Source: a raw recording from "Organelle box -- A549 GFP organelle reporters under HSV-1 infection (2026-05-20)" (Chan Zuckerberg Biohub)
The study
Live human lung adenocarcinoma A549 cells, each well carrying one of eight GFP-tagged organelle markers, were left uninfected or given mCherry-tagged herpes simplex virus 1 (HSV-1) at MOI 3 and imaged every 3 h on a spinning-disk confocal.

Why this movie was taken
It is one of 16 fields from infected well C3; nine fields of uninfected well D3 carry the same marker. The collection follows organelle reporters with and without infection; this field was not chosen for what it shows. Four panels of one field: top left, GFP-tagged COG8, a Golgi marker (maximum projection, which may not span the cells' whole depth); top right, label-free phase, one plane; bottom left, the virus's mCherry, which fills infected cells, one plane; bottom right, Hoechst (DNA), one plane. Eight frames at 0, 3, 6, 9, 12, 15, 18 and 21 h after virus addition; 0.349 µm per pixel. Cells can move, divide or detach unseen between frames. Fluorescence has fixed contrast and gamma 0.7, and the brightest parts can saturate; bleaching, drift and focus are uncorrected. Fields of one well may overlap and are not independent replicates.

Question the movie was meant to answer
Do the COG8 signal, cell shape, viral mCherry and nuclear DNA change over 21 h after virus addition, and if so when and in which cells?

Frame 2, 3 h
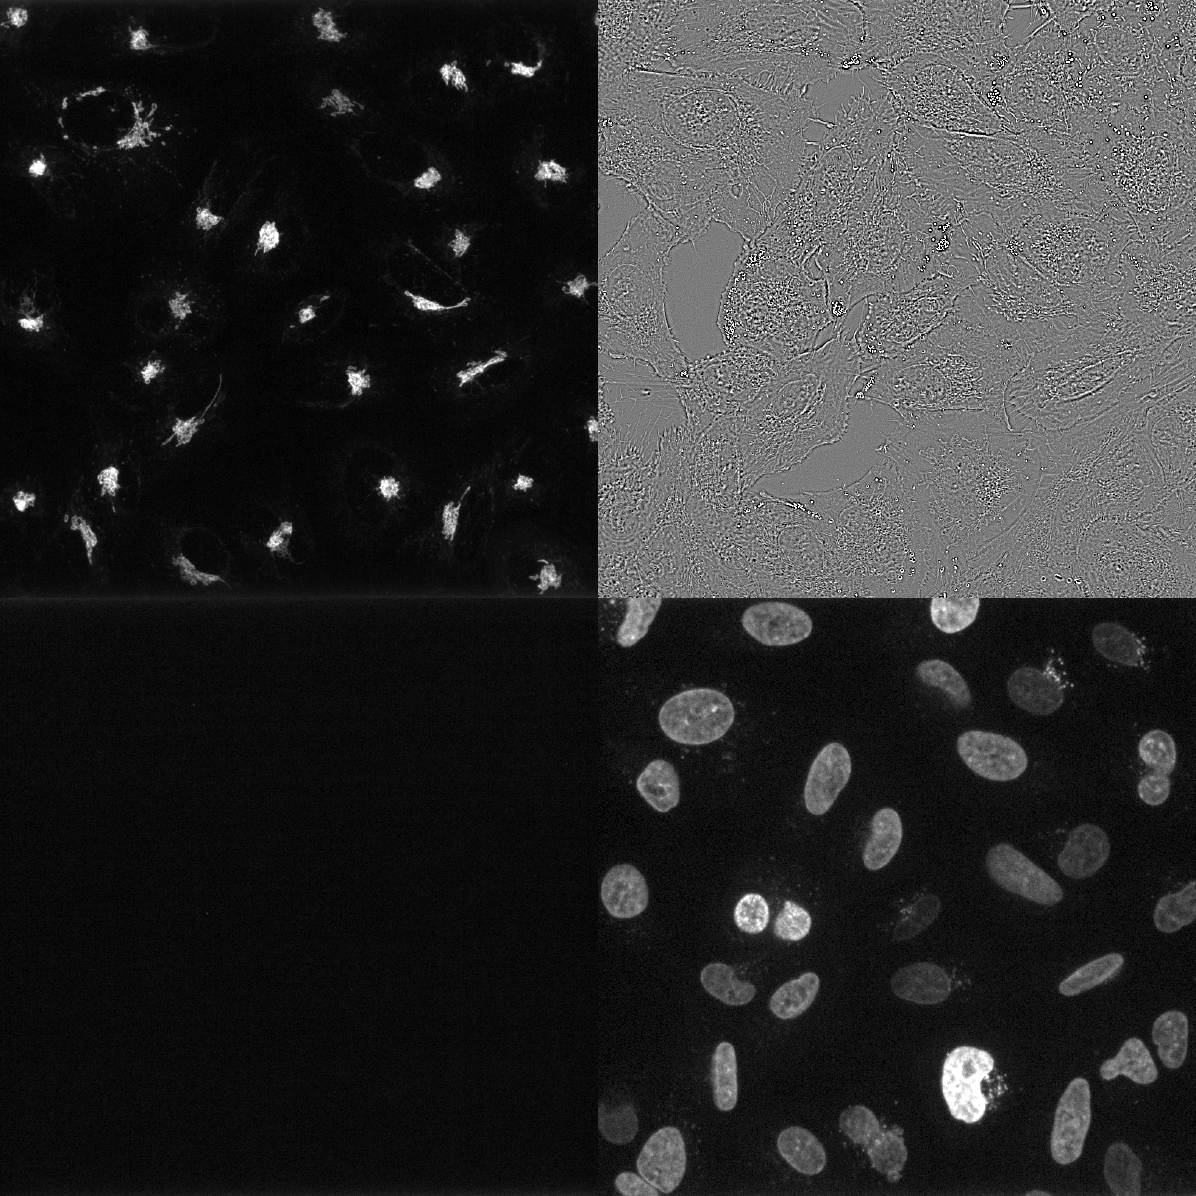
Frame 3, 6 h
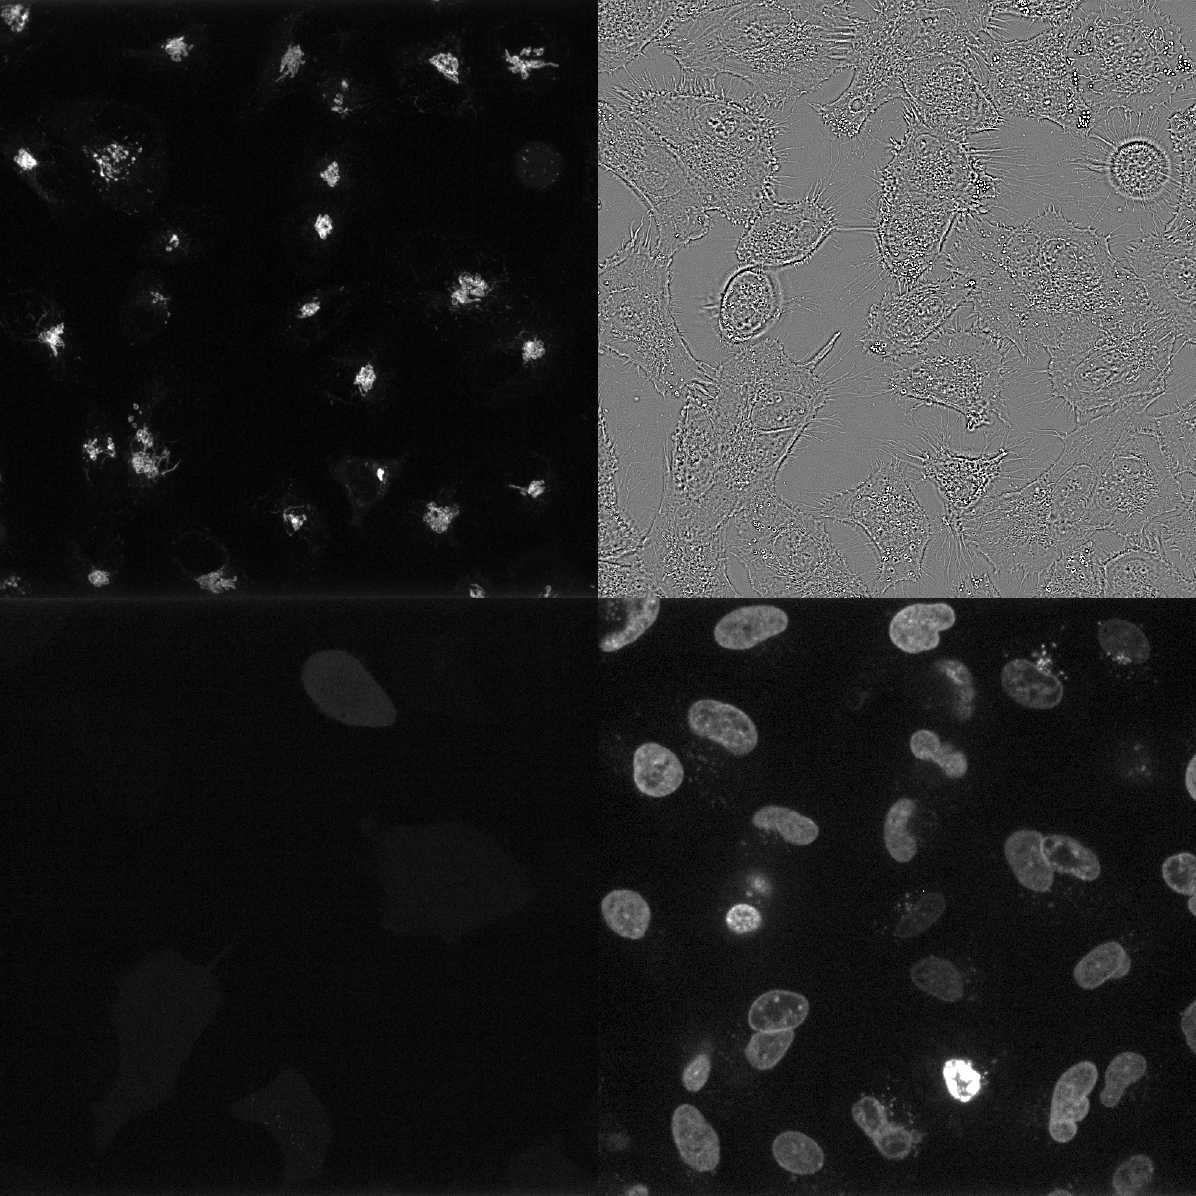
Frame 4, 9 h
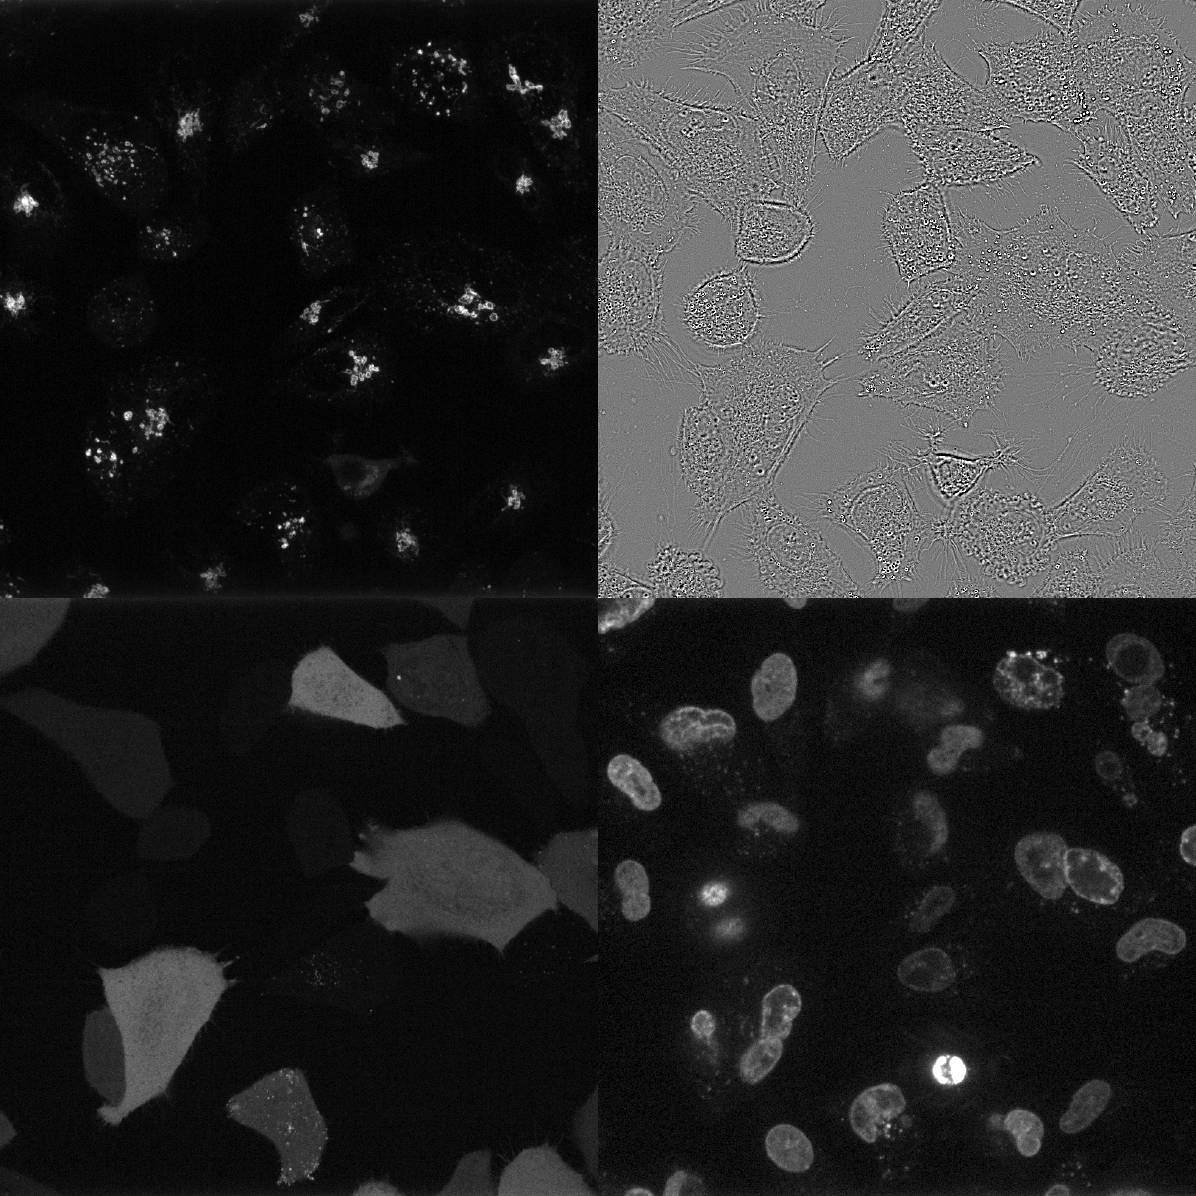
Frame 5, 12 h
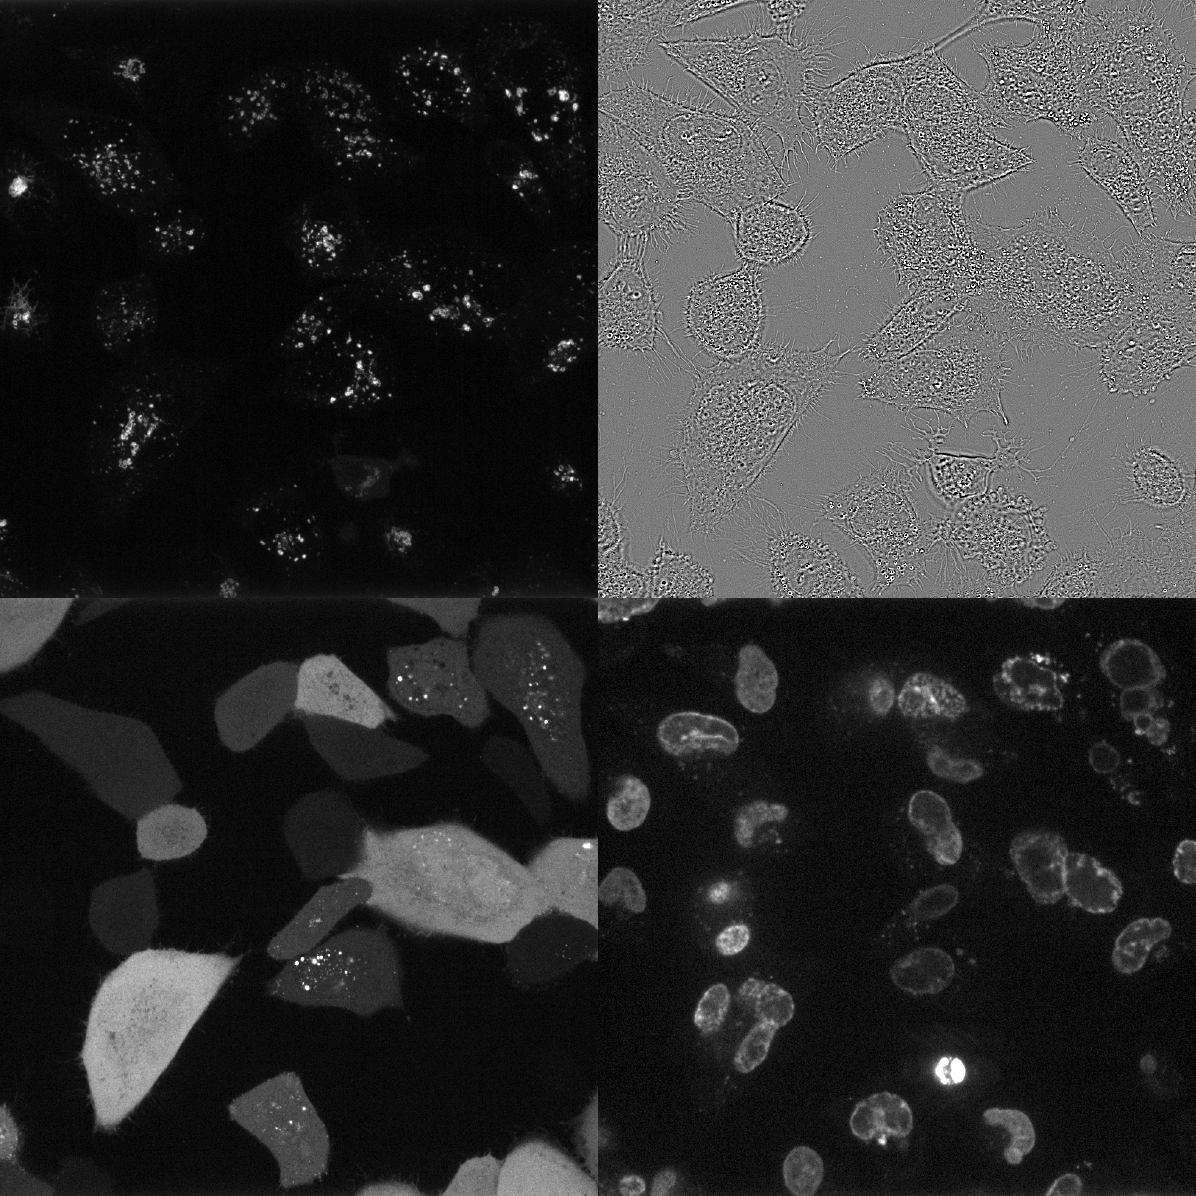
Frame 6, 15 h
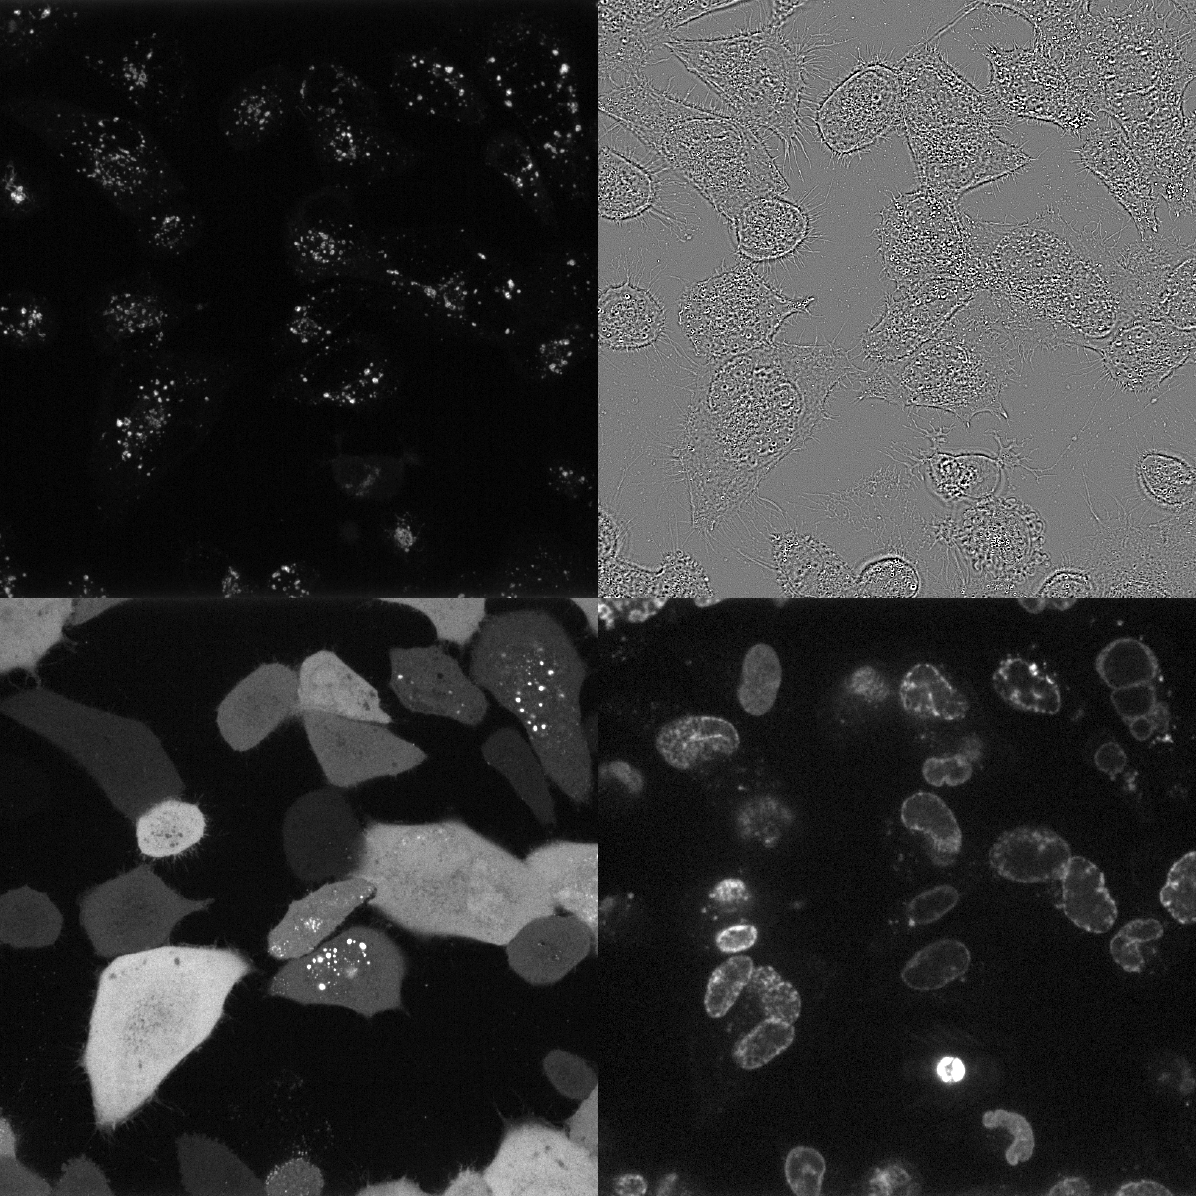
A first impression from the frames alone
Possible selective cell fusion, beginning as early as 3-6 h. Frames: nuclei that were apart at 3 h abut at 6 h inside evenly mCherry-filled bodies. Separate COG8 groups gather into one, and a third nucleus joins one body by 12 h, while other touching cells keep sharp mCherry boundaries to 21 h. Knowledge: HSV-1 glycoproteins can fuse cells, and some strains fuse cells directly from incoming virions. Inference: fusion at 3-6 h, before much new glycoprotein is expected, would point to fusion by incoming particles. Overlap, lobed nuclei or pre-existing binucleate cells could mimic it.

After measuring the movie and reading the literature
Some HSV-1-infected lung cells fuse within hours
In three of four filmed fields of one herpes-infected lung-cell well, a few neighbouring cells (five bodies in all) appear to merge into shared bodies between 3 and 12 hours, twice with the dividing edge seen to vanish; what causes the fusion was not tested.

What is missing comes first: there is no membrane label, inhibitor or strain identity, and uninfected fields have no cytoplasmic label. So fusion can be judged from mCherry in infected cells, but its cause cannot be tested, and the control is partial.

Within that limit, a few cells do appear to fuse: 5 bodies in 3 of 4 fields of one well. In the main field, two pairs of cells with separate nuclei and COG8 clusters at 3 h are by 6 h single, evenly filled bodies. mCherry is invisible at 3 h, so these alone would only suggest fusion. Firmer evidence comes from 2 mergers in which an edge is seen and then lost. At 9 h a dim cell meets the left body across a sharp step (79 against 254); at 12 h no step remains (461-540) and three nuclei lie inside. In C_3_1 a bright and a dim cell at 6 h (31 against 14) are one even binucleate body at 9 h. In C_3_6 three cells at 3 h become one body at 6 h. C_3_9 is ambiguous.

The images could mislead. COG8 is a projection, mCherry a single plane, and frames are 3 h apart. The third cell seems to lie partly under the left body at 6 h, so overlap is real, though it does not easily explain a lost edge that stays lost to 21 h. Clipping does not explain it. Automatic counts of touching nuclei did not separate infected from uninfected, and by eye two uninfected fields showed paired but no gathering cells.

Three measured neighbour contacts in the main field kept an edge to 21 h, so fusion there is selective; one of these edges weakened from 8.5-fold to 1.9-fold. Three other cases in C_3_1 and C_3_9 drift towards equal levels late and are unresolved, which weakens any claim that fusion stops.

Fusion by incoming particles does not follow from the timing. Both edge-loss mergers joined cells already making mCherry, and 2 of 4 bodies formed by 6 h had a faintly lit member at 3 h; the other 2 had none. New glycoprotein is favoured, by inference only. Fusion from without is described for a special strain at high MOI.

HSV-1 syncytia are long known, rare without help in ordinary strains and partial in some. What is left as new is modest: a live record in A549 cells at 3-12 h. A link to early nectin-1 loss is a hypothesis.

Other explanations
Fusion by incoming particles (from without): ~20% for at least some of the 4 bodies formed by 6 h; not excluded. For: early, MOI 3, no clear mCherry at 3 h in 2 of 4. Against: 2 mergers come after 6 h between expressing cells; the paper read ties this to high MOI and a special gB.
Overlap of separate cells: ~8%. For: single-plane mCherry, 3 h gaps, and the third cell seems to lie partly under the left body at 6 h before being separate at 9 h. Against: edge lost, even level, all three nuclei in the same plane, even to 21 h.
Pre-existing binucleate cells: against for tracked cases (separate nuclei and COG8 at 0-3 h), but they exist: C_3_9 from 0 h, D_3_4 throughout. A tracking error over 3 h could turn one into an apparent merger.
Division or failed cytokinesis: against; interphase nuclei with separate COG8 came together.
Lobed nuclei: real here, spoil automatic counts, cannot remove an mCherry edge.
mCherry passing through bridges without full fusion: unlikely, as nuclei and COG8 also gather, but no membrane label excludes it.

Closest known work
Nearest: PMC5962101 (opened): cell fusion rarely occurs in HSV-1 infection; wild-type strains make syncytia in Vero cells with salubrinal, scored in fixed cells at 12-18 h. Same: HSV-1 cell fusion, MOI up to 3. Differs: drug, Vero, endpoint.
PMC10892784 (opened): ANG fuses cells from without at high MOI without viral protein expression, through gB changes. The first reader's mechanism; special strain, no live timing.
PMC10675736 (opened): strain HB94 forms syncytia strongly and HN19 only a little (Vero, MOI 0.01, 24 h). Same: partial fusion with gathered nuclei.
PMC4488439 (opened): R7020 makes syncytia in smooth muscle cells at 24 h; wild type rarely does in vitro.
PMC3131258 (opened): fusogenic HF-derived viruses in oral cancer cells at 24-48 h.
PMC10950026 (opened): newly made gD depletes nectin-1 in keratinocytes, from 2 h, complete by 6 h, blocking superinfection; not a fusion study.
PMC13556964 (opened): review; passages returned gave no A549 time course. PMC3698045 (opened): HSV-1 in A549; no syncytia in passages returned. PMC1779275 (abstract only): ANG path fusion from without.
Left as new: only that mergers were followed live, in A549 cells, from 3-12 h. My search covered open papers only.

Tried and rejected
Measurements against or not helping:
1. Fraction of touching nuclei, four C fields against two D: 0 h 0.07-0.32 / 0.16-0.37; 6 h 0.12-0.19 / 0.10-0.15; 9 h 0.32-0.41 / 0.15-0.20; 12 h 0.06-0.32 / 0.18-0.23; 21 h 0.21-0.53 / 0.19-0.27. It does not separate infected from uninfected steadily; lobes are split and D gets crowded. So the first reader's refuting test (equal multinucleate frequency in D) is not settled.
2. 3 h mCherry in main-field partners: highest z 2.6, already 1.8 at 0 h; others 1.5 or less; the same test finds a bright cell in C_3_6 at z 13.5.
3. Late levels approaching without a clean merger, not counted: C_3_9 (275,340), even at 12-15 h but 362 against 657 at 21 h; C_3_1 (425,220), oblique edge still visible; C_3_1 (250,180), ~150 on both sides at 21 h with an edge visible. They could be late fusion or overlap.
4. The lasting edge above the left body shrinks from 8.5-fold to 1.9-fold: own expression or slow exchange, not resolved.
5. Area at 12 h is 7% below the sum at 9 h, and the left body was larger at 6 h (1702 µm²) than at 9 h (1435), at different thresholds.
Display: mCherry is one plane, not a projection; below 0.1% of pixels saturate, so even fill is not clipping. Gamma was undone for profiles. Averaging across a 19-pixel band could blur a faint oblique edge, but finds the known edges. COG8 is a projection, so its merging alone could be overlap. Only 3 h frames: moves between them are unseen.

